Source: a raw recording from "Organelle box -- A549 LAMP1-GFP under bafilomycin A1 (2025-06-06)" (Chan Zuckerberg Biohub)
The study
Live, uninfected A549 human lung adenocarcinoma cells, endogenously GFP-tagged at LAMP1 (a lysosome marker), were given bafilomycin A1 (5 or 50 nM), which blocks lysosomal acidification, or DMSO vehicle. Imaging began about 3 h or 20 h after treatment, with nine fields for each of six conditions.

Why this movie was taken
It is one field of the 50 nM, 3 h condition, part of a collection comparing dose and treatment time; it was not selected for what it shows. Top left: LAMP1-GFP. Top right: brightfield, one plane. Bottom left: nuclear stain. Bottom right: merge, GFP green and nuclei magenta. Only four frames, at 3, 4.65, 5.65 and 6.65 h after treatment, so there is no pre-treatment frame, and cells can move, divide or detach unseen between frames. Scale 0.349 µm per pixel. Spinning-disk confocal; GFP is a maximum projection that may not span the cells' whole depth. Display contrast is fixed with gamma 0.7, and the brightest parts can saturate. Bleaching, drift and focus were not corrected. Fields of one well may overlap and are not independent replicates.

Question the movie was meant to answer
Between 3 and 6.65 h in 50 nM bafilomycin A1, do the size, number, brightness or position of LAMP1-GFP structures, or the cells and nuclei, change, and if so how?

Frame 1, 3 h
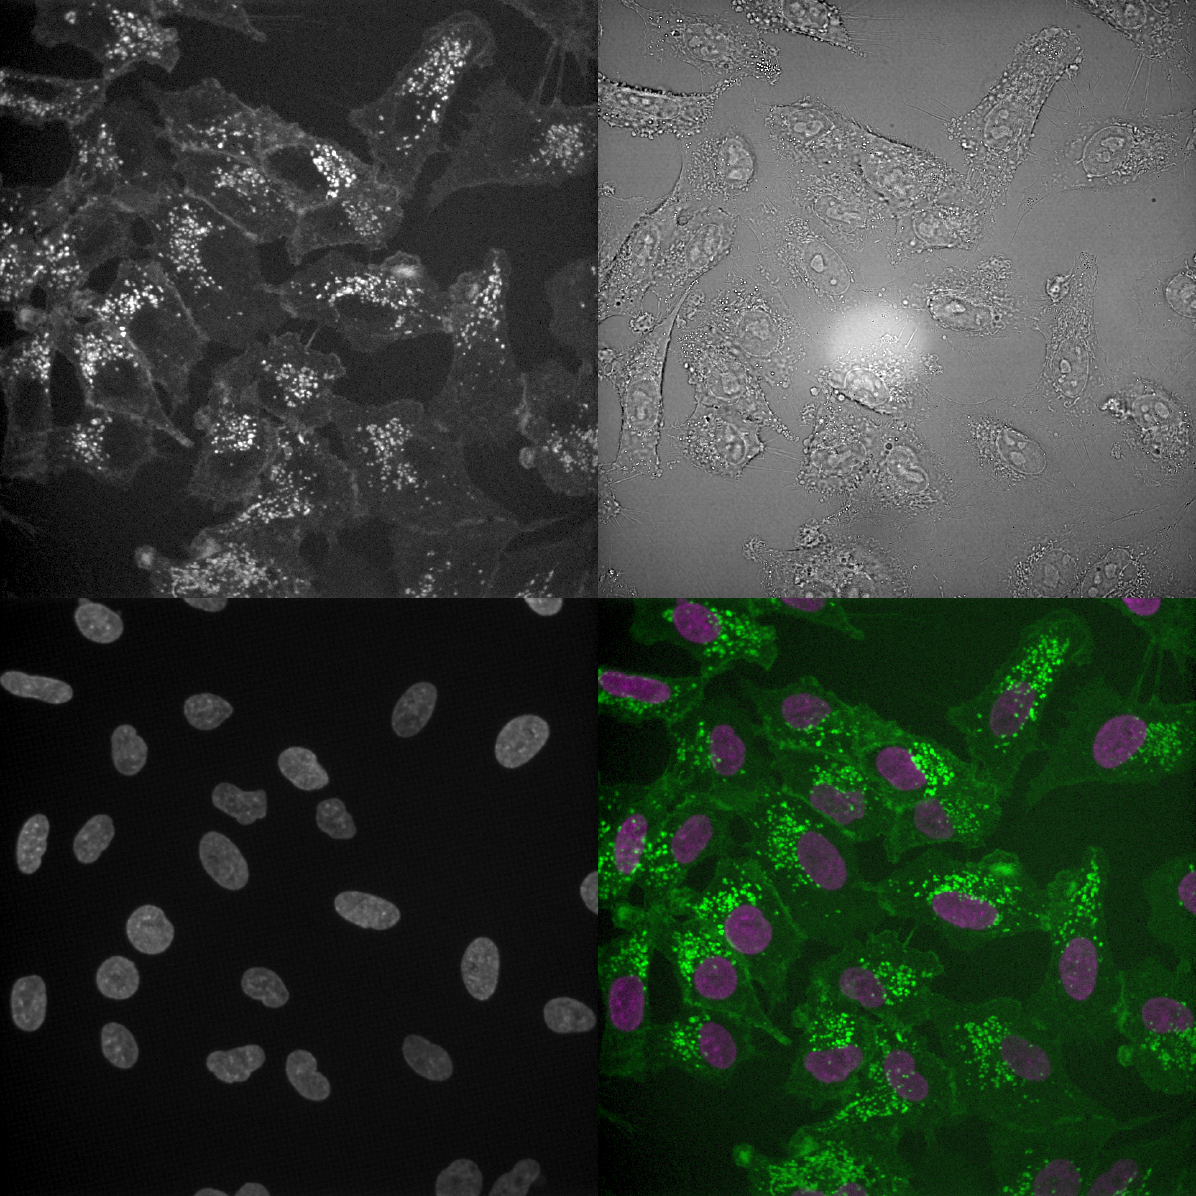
These A549 lung carcinoma cells break down endocytosed and autophagic cargo in lysosomes, whose membranes are packed with the glycoprotein LAMP1. Normally the V-ATPase pumps protons into the lumen, giving the low pH that acid hydrolases need, while dynein and kinesin set whether lysosomes gather near the nucleus or spread outward. Bafilomycin A1 blocks the V-ATPase, so the experiment asks how this compartment changes when it cannot acidify. LAMP1-GFP shows where the protein is, not luminal pH or degradation.

After 3 h of drug, the cells still hold many discrete LAMP1 compartments, mostly massed on one side of the nucleus and thinning toward the periphery, probably around the microtubule-organizing centre. Cells differ: one in the upper centre packs unusually bright, coarse structures against its nucleus, whereas others carry finer, scattered puncta. LAMP1 also faintly outlines cell edges, consistent with a plasma-membrane pool, which LAMP1 is known to have.

The cells remain spread and attached, but several, such as the elongated cells at upper left and upper right, carry rows of small beads along their margins, probably small surface blebs or vesicles. Their nuclei are smooth ovals or indented, one with a small attached bud, and none is mitotic or fragmented, so overt death is not apparent. A vehicle field of the same age also has beaded cells, and its brighter puncta are equally wide (about 1.1 µm, blurred by the optics). Neither the beading nor the puncta can therefore be credited to bafilomycin; this is the baseline for later change.

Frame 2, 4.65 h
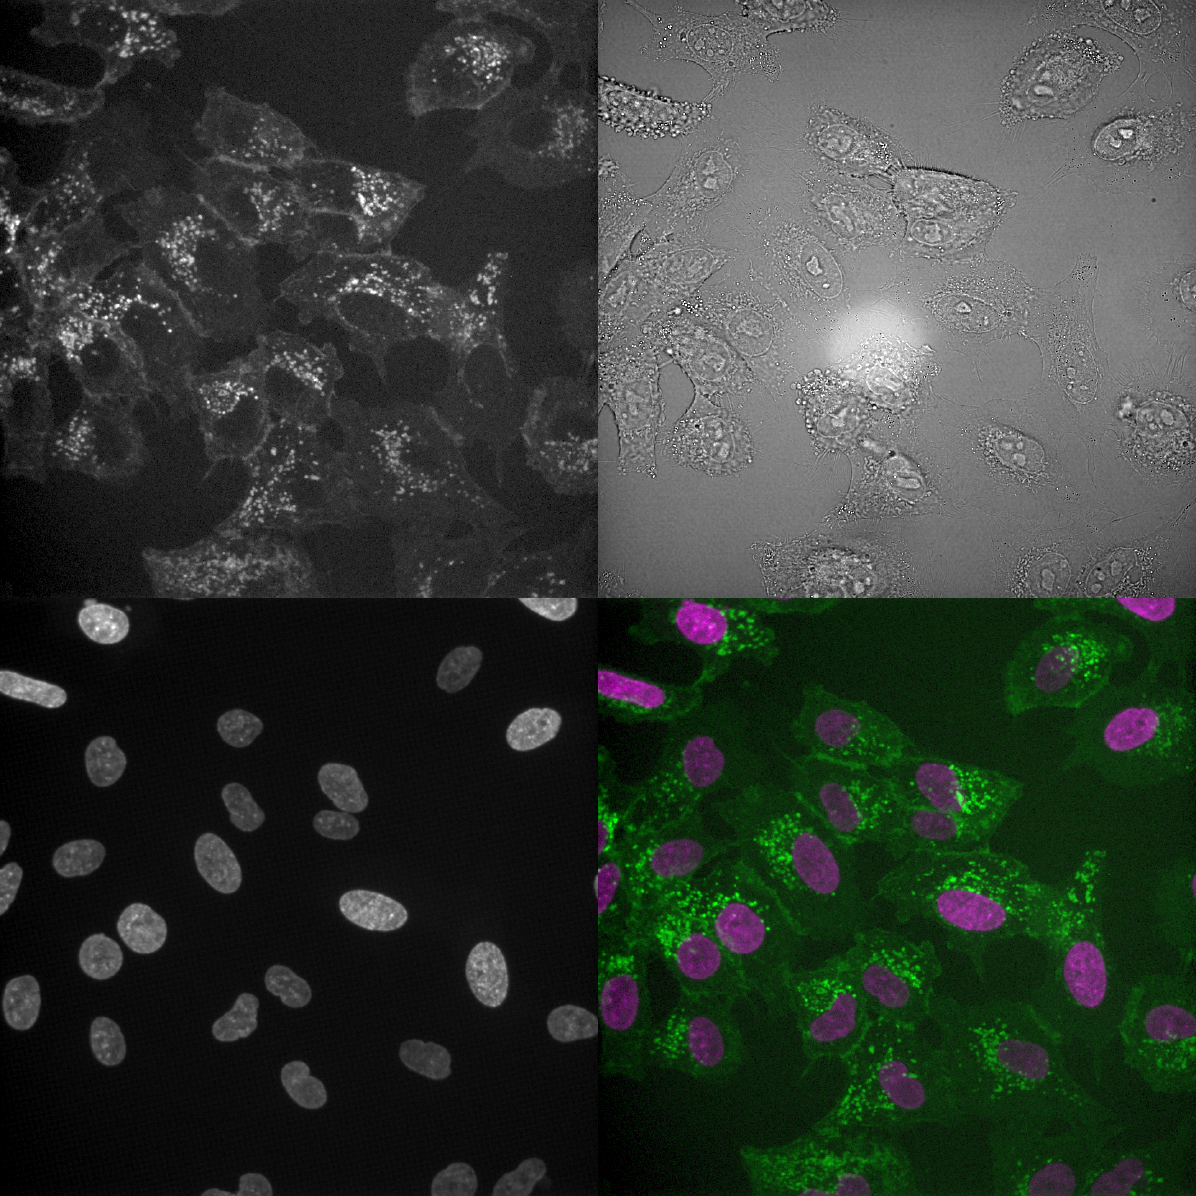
The cells stay attached and motile while their LAMP1 compartments dim without changing size or place. The brighter puncta keep about 73% of their intensity, the coarse cluster in the upper-centre cell included, yet their apparent width stays near 1.1 µm and the clusters keep to the same side of the nucleus, so there is neither dispersal nor swelling. The faint plasma-membrane LAMP1 outlines fade less. A vehicle field imaged the same way loses a similar share over this interval (78% kept), with the same puncta-over-membrane difference, so V-ATPase block is not needed to explain it. Bleaching is the likeliest cause; unchanged puncta width argues against defocus. A small real loss of LAMP1 from lysosomes could hide beneath it.

The upper-right cell has shortened from an elongated to a broader form and moved, carrying its LAMP1 cluster with it, probably as part of migration. Its lower neighbour near the edge withdraws a broad projection, and that cell's nucleus becomes smaller (about 250 to 210 µm²), so it is starting to retract. The upper-centre cell and the cell below it press together, with a LAMP1-bearing border still running between their nuclei.

Several nuclei now stain more strongly while others barely change. Vehicle nuclei brighten too, so with outlines intact and no condensation this probably reflects unequal dye uptake or efflux rather than death.

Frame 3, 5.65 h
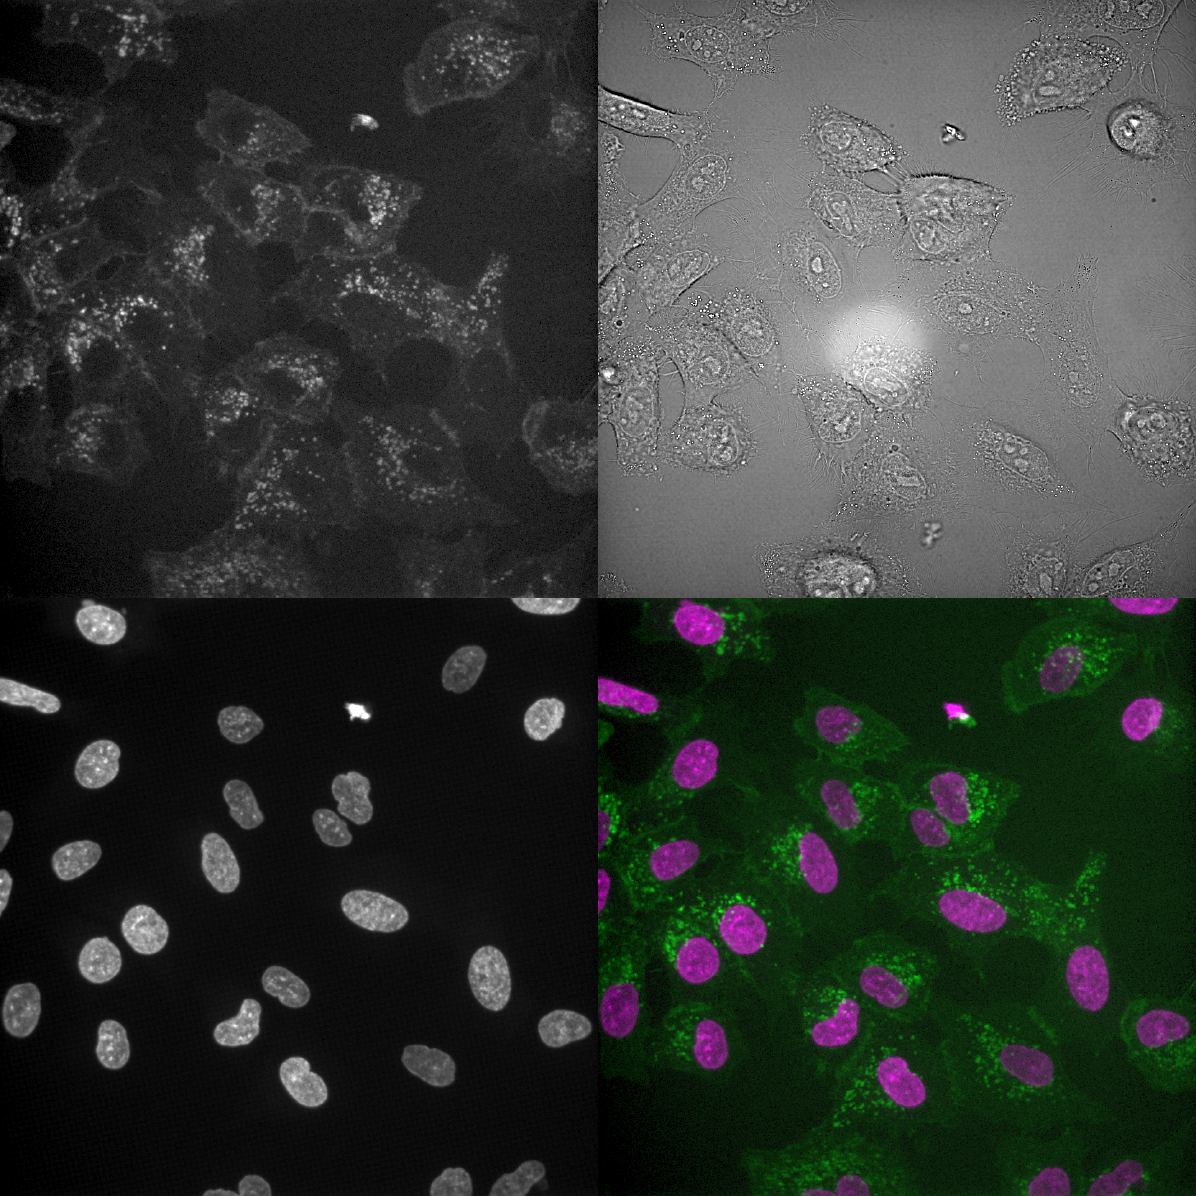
The LAMP1 compartments fade again but keep their arrangement: puncta still sit on the same side of most nuclei, equally wide and not scattered. They keep about 68% of their previous intensity, close to the loss in the longer first interval and to the 70% kept in a vehicle field, so the fading follows the number of exposures more than time or drug. The plasma-membrane outlines weaken as well, which also favours bleaching over selective loss from lysosomes.

The cell near the upper-right edge, already retracting, draws in further and rounds up, leaving thin fibres on the substrate, and its nucleus shrinks by about a quarter and becomes uneven. Its chromatin is not condensed into chromosomes or fragments, so retraction, early mitotic rounding and early stress all remain possible. Its larger neighbour above widens slightly but does not regain its earlier elongated form.

A compact, intensely DNA-stained clump carrying LAMP1 signal, roughly a tenth of a nucleus in area, appears in a previously empty gap. It is probably a dead-cell remnant that drifted in, since no cell there was seen dying. Nearly all attached nuclei keep their shape and stain more strongly, typically 1.6-fold; vehicle nuclei rise by a similar factor, so this is continued dye uptake rather than a bafilomycin effect.

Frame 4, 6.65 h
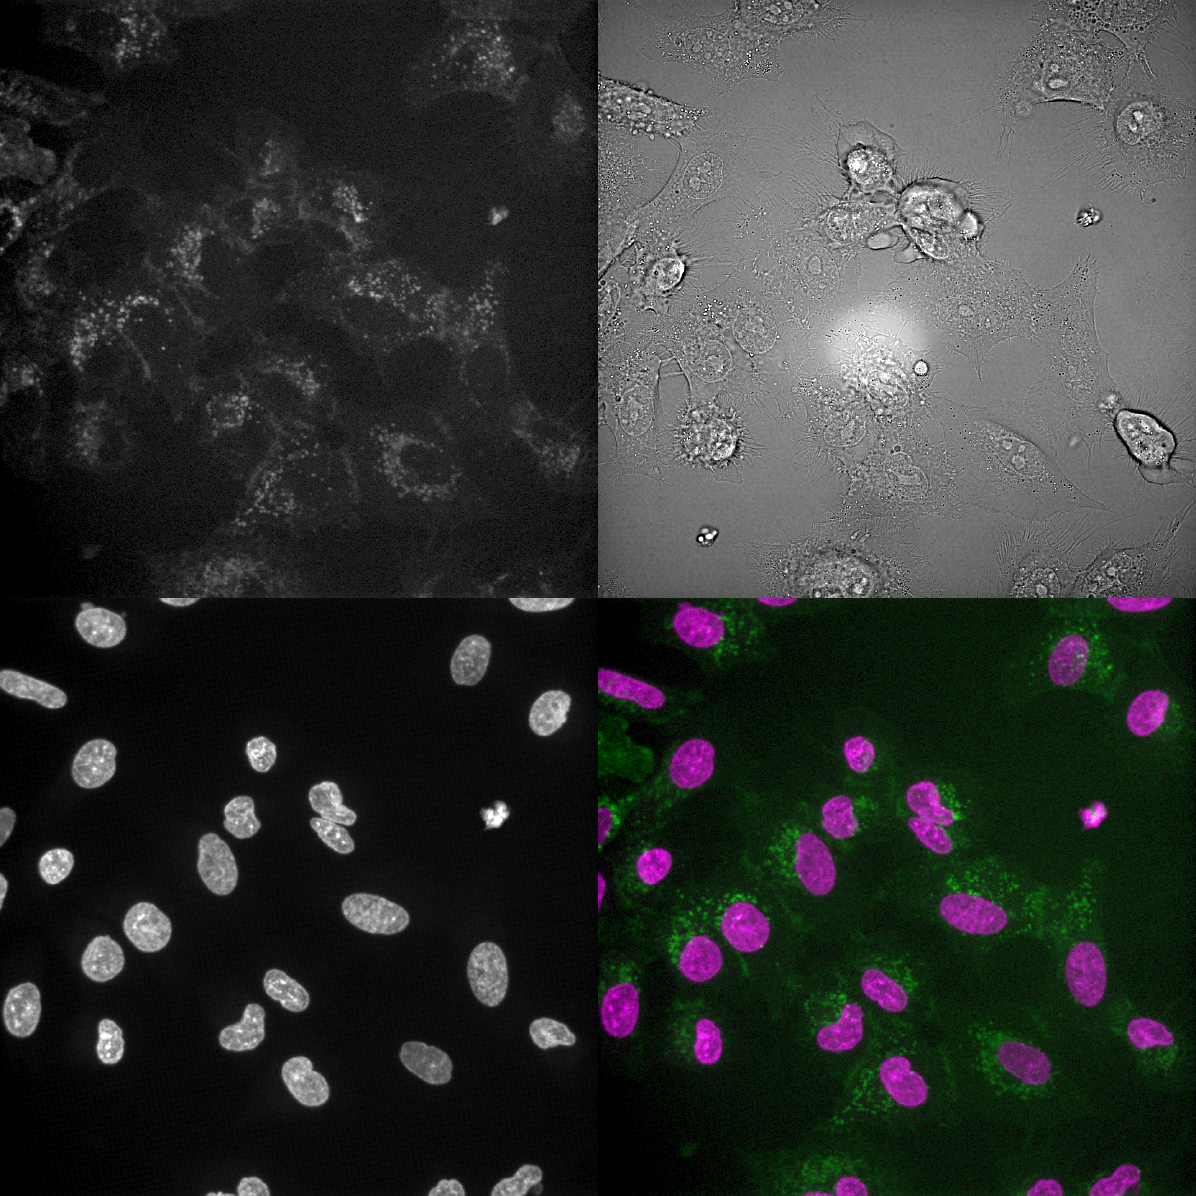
Several cells now pull in and bleb, the clearest whole-cell change so far. In the upper centre, the coarse-cluster cell and the neighbour pressed against it contract as a pair, and the cell to their upper left rounds up strongly; one at the left, a spiky one at lower left and one at the right edge also contract. Large blebs bulge from the pair and the right-edge cell, suggesting actomyosin contraction with loosening adhesion. Nuclei compact with their cells: four lose about a quarter to a third of their area (for example 171 to 113 µm²) and brighten or crease, but none has fragmented.

Early apoptosis or reversible stress is possible. A 3 h vehicle field shows little such contraction, and two other 50 nM fields show much or a little, which hints at a drug contribution. Yet in a 20 h vehicle field most cells round and bleb during the same imaging series, so bafilomycin is not required; illumination of dye-loaded nuclei, which can cause damage and apoptosis in other work (PMC6123973), is a strong alternative.

The cell that rounded at upper right has partly respread, its interphase nucleus still small, arguing against mitosis or committed death there.

LAMP1 fades further, as in vehicle, and plasma-membrane outlines nearly vanish. Surviving puncta stay juxtanuclear without clear enlargement; they bunch tighter in two upper-centre cells but not in the left or spiky cell. The DNA-stained clump has probably drifted about 60 µm, and an unstained clump appears at lower left.

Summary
Lysosomes digest endocytic and autophagic cargo in an acidic lumen, and LAMP1 marks their membranes. Bafilomycin blocks the V-ATPase that acidifies them, but this reporter shows neither pH nor digestion. At 3 h, spread A549 cells, some already beaded with small blebs or vesicles, held many bright LAMP1 puncta, mostly gathered beside the nucleus, plus faint plasma-membrane LAMP1. The puncta then dimmed by about 30% at each frame, without changing apparent width (about 1.1 µm) or leaving their place, and plasma-membrane LAMP1 faded too. A vehicle field fades almost as much, so bleaching explains most of it. Cells kept moving; one at upper right was retracting by 4.65 h, rounded at 5.65 h and had partly respread by 6.65 h. At 6.65 h several cells had contracted, some with large blebs, and four nuclei had lost a quarter to a third of their area. Actomyosin contraction with weakened adhesion is likely. Its trigger is unknown, and it also occurs in vehicle cells of the 20 h series. Nuclei stained more strongly over time, as in vehicle, probably through dye uptake. No attached nucleus visibly fragmented; the DNA-stained clump first seen at 5.65 h was probably debris.

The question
Partly answered. The brighter LAMP1 puncta keep about 34% of their intensity by 6.65 h, against 40% in one 3 h vehicle field and 41% in one 5 nM field. Detected puncta fall from about 2,040 to 1,120, but dimming the 3 h image to the final level gives the same number, so no loss of lysosomes need be inferred. Their width does not change measurably, although growth below optical resolution would be missed. Most stay juxtanuclear; some contracted cells bunch them tighter at 6.65 h. Cells and nuclei change most between 5.65 and 6.65 h, when several cells contract or bleb and their nuclei shrink or crease, while most other nuclei keep their size. Other 50 nM fields contract to varying degrees, the 3 h vehicle field hardly does, and a 20 h vehicle field does so massively. Bafilomycin is therefore not the necessary cause; with one vehicle field per time, a sensitizing effect remains possible. Changes before 3 h are unseen.

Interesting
1. Neighbouring upper-centre cells contract in the same interval (5.65–6.65 h), while the upper-right cell partly recovers. Vehicle cells filmed in the 20 h series round and bleb too, so cumulative light with the nuclear dye may be the trigger, perhaps with bafilomycin lowering the threshold. The shape changes are clear, the cause is not. Test with frequent low-light imaging, DMSO and unilluminated controls, no-dye wells, a caspase reporter, and ROCK inhibition.

2. The two nuclei of the blebbing upper-centre pair share one brightfield outline from 4.65 h, yet a LAMP1-bearing border still runs between them at 4.65 and 5.65 h. They are therefore most likely two tightly pressed cells that contract together, not a fused one; confidence is moderate. A membrane label, mixed-colour cells and z-stacks would confirm it.

3. In a cell at lower right of centre, LAMP1 puncta sit mainly on one side of the nucleus at 3 h, begin spreading around it by 4.65 h and form an arc by 6.65 h. The nucleus moves less than about 3 µm between frames and keeps its orientation, which favours lysosome transport over the nucleus sliding beneath them; this is one cell. Tracking with microtubule and centrosome labels, with and without dynein inhibition, would test it.

